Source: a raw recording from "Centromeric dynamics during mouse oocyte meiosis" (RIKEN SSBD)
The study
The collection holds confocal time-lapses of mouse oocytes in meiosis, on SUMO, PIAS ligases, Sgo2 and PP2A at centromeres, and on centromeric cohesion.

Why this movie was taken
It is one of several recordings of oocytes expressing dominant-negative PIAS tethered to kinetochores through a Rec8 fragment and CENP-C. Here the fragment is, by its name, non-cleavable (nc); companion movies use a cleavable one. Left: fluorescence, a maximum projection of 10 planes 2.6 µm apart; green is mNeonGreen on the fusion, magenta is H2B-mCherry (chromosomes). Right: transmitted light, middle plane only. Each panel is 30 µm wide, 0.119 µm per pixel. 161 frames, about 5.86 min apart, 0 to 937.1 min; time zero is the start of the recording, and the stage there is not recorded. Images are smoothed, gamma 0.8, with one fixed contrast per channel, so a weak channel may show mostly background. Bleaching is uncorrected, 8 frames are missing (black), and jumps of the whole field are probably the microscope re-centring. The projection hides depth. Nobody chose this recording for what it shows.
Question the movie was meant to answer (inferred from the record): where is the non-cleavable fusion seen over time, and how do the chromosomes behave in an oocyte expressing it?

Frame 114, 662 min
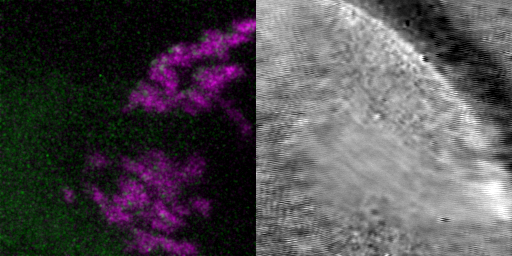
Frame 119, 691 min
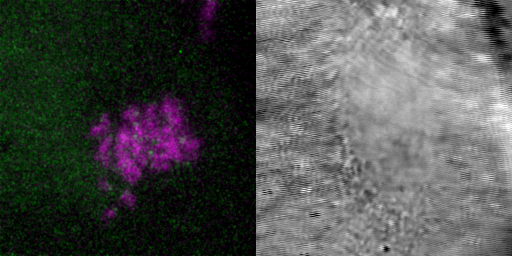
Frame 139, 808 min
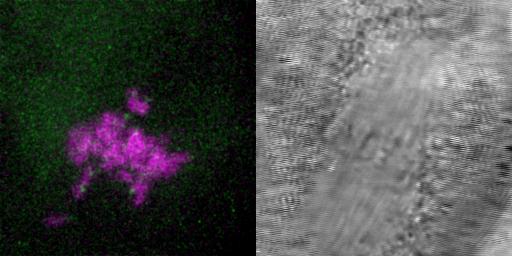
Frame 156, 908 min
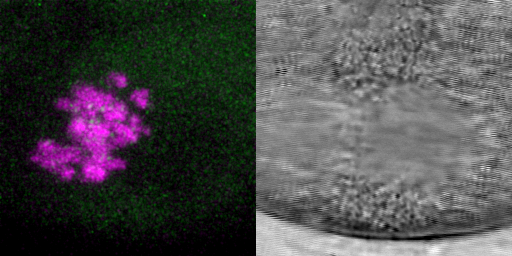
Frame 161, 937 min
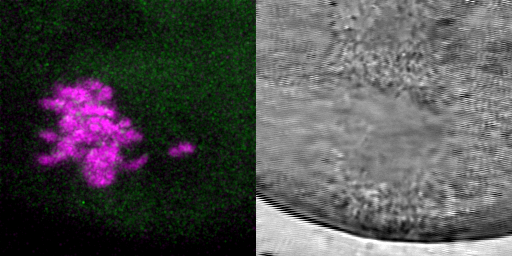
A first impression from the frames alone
Small chromosome bodies keep leaving and rejoining the meiosis II band. Seen: small bodies lie off both faces at 750 min. At least one stays 11-15 µm from the band centre from about 756 to 808 min. Almost everything gathers at 838-873 min, then bodies are out again at 879, 908 and 937 min. Known: chromosomes in normal metaphase II stay within about 2 µm of the equator (PMC6680117). Inference: these are either dyads with unstable attachment or sister chromatids separated early. Early separation would be surprising with a Rec8 fragment meant to resist separase, so the identity of the bodies bears directly on whether the construct holds sisters together. A PIAS effect on attachment or correction is possible but has no control here.

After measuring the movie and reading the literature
Chromosome pieces keep leaving the egg's chromosome band
In one mouse egg, small chromosome pieces kept leaving the chromosome band and coming back; 50 of 58 sightings carried DNA signal closer to one chromatid than to a joined pair, which suggests, but does not prove, that sister chromatids had come apart too early.

What could not be tested comes first: there is no uninjected or wild-type-fusion control, no z-stack, and centromeres on the loose bodies are too dim to count. Cause is therefore untested.

The motion is real. In frames 121-161, 26 of 37 usable frames have a body more than 6 µm from the band centre. A body is 11-15 µm away in 10 of 10 frames from 756 to 808 min; nearly everything gathers at 838-873 min, then bodies are out again. Scatter declines with time. This is 140-330 min after prometaphase II begins, whereas normal eggs congress in 70±20 min and then stay within about 2 µm; early prometaphase excursions can reach 15 µm.

Maximum projection cannot create these in-plane distances or gaps. It can hide connections, merge overlapping bodies and, with 2.6 µm planes, smoothing and gamma 0.8, distort brightness. The motion survives this; the DNA content is the weaker part.

For content I used isolated meiosis I bivalents as a ruler. In this oocyte the corrected median is 0.96 chromatids, with 50 of 58 sightings below 1.5, and 0.88-0.96 across three thresholds; the brighter half reads 1.09. Sightings repeat bodies over time. Against this, the other four oocytes read 1.17-1.32, with brighter halves at 1.42-2.63; in mut_L6 the bright bodies look like dyads, and absolute ratios there and in L32 (0.46) approach the dyad value of 0.5. An anaphase I dyad control gave too few clean dyads to settle it. I therefore claim single chromatids only for this oocyte, at about 0.6.

The excursions repeat in 4 of 4 informative companion movies, two non-cleavable and two cleavable; a fifth follows the polar body. The cleavable pair does not fit a simple rescue, but two oocytes cannot carry that.

The first reader found early separation surprising given a separase-resistant Rec8 fragment. The fragment is more likely a linker in a kinetochore tether than a cohesin joining sisters (inference). The likely source, Ding et al. 2018, seen only as a citation and not opened, is titled for SUMO-dependent maintenance of centromeric cohesion through meiosis I-II, so early sister separation would be the expected result. The nearest paper opened, PMC12436617, cites it, shows single chromatids in metaphase II by another route and explains their failure to attach stably. What is left is descriptive.

Conclusion: real behaviour, probably wandering separated sisters in this oocyte, possibly mixed with dyads elsewhere; of low novelty. Spreads with centromere counts and matched controls would decide.

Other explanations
1. Intact dyads with unstable attachments, alone: about 0.25. For: intermediate content in four other movies, dyad-like bright bodies in mut_L6, doublets in main; normal prometaphase II dyads travel 6-7 µm and a few reach 15 µm. Against in main: 50/58 below 1.5 and late timing. A mixture of dyads and chromatids is likely in the other movies.
2. Slow congression from injection, tether overexpression or phototoxicity, with ordinary dyads: about 0.1. For: no control, and scatter declines in main, mut_L4, mut_L6 and L52. Against: published metaphase II maximum distance of 1.9±0.6 µm, and re-emergence after near-complete gathering.
3. Chromosome fragments or imaging artefact: about 0.05. For: far bodies at frames 132-143 read 0.4-0.6, which may be fragments or defocused chromatids. Against: clear in-plane gaps.
If sisters did separate, a CENP-C tether effect independent of PIAS cannot be told from a PIAS effect here.

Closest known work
Nearest opened: PMC12436617. Same: single sister chromatids in metaphase II mouse oocytes, the statement that unlinked sisters cannot form tension-bearing bipolar attachments, and a citation of Ding 2018 for SUMO-dependent maintenance. Differs: uncontrolled separase, scored on spreads.
PMC8629431 (opened): live imaging of bivalents becoming single chromatids after meiosis I when centromeric Rec8 is cut; different cause.
PMC6680117 (opened): normal MII dynamics, the baseline.
PMC8013787 (opened): normal arrest has 20 dyads.
Ding 2018 (not opened, citation only): very probably the source.
PMC11442388 (not opened, abstract): Aurora B/C and MII alignment, relevant to the dyad rival.
Left as new: at most a description of repeated leaving and rejoining in these oocytes; not a new mechanism.

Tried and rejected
Tilted plate, field drift and polar-body contamination as full explanations. Area ratio as ploidy evidence, replaced by calibrated H2B share. Anaphase I dyads as positive control: attempted, too few clean pieces to be decisive. Green foci to tell cleavable from non-cleavable: no clear separation. L31: follows the polar body. Centromere counts on bodies: too dim. Sister tracking at 6-min steps: not attempted. Earlier draft called most bodies in all movies single chromatids; narrowed to the main movie after a check.

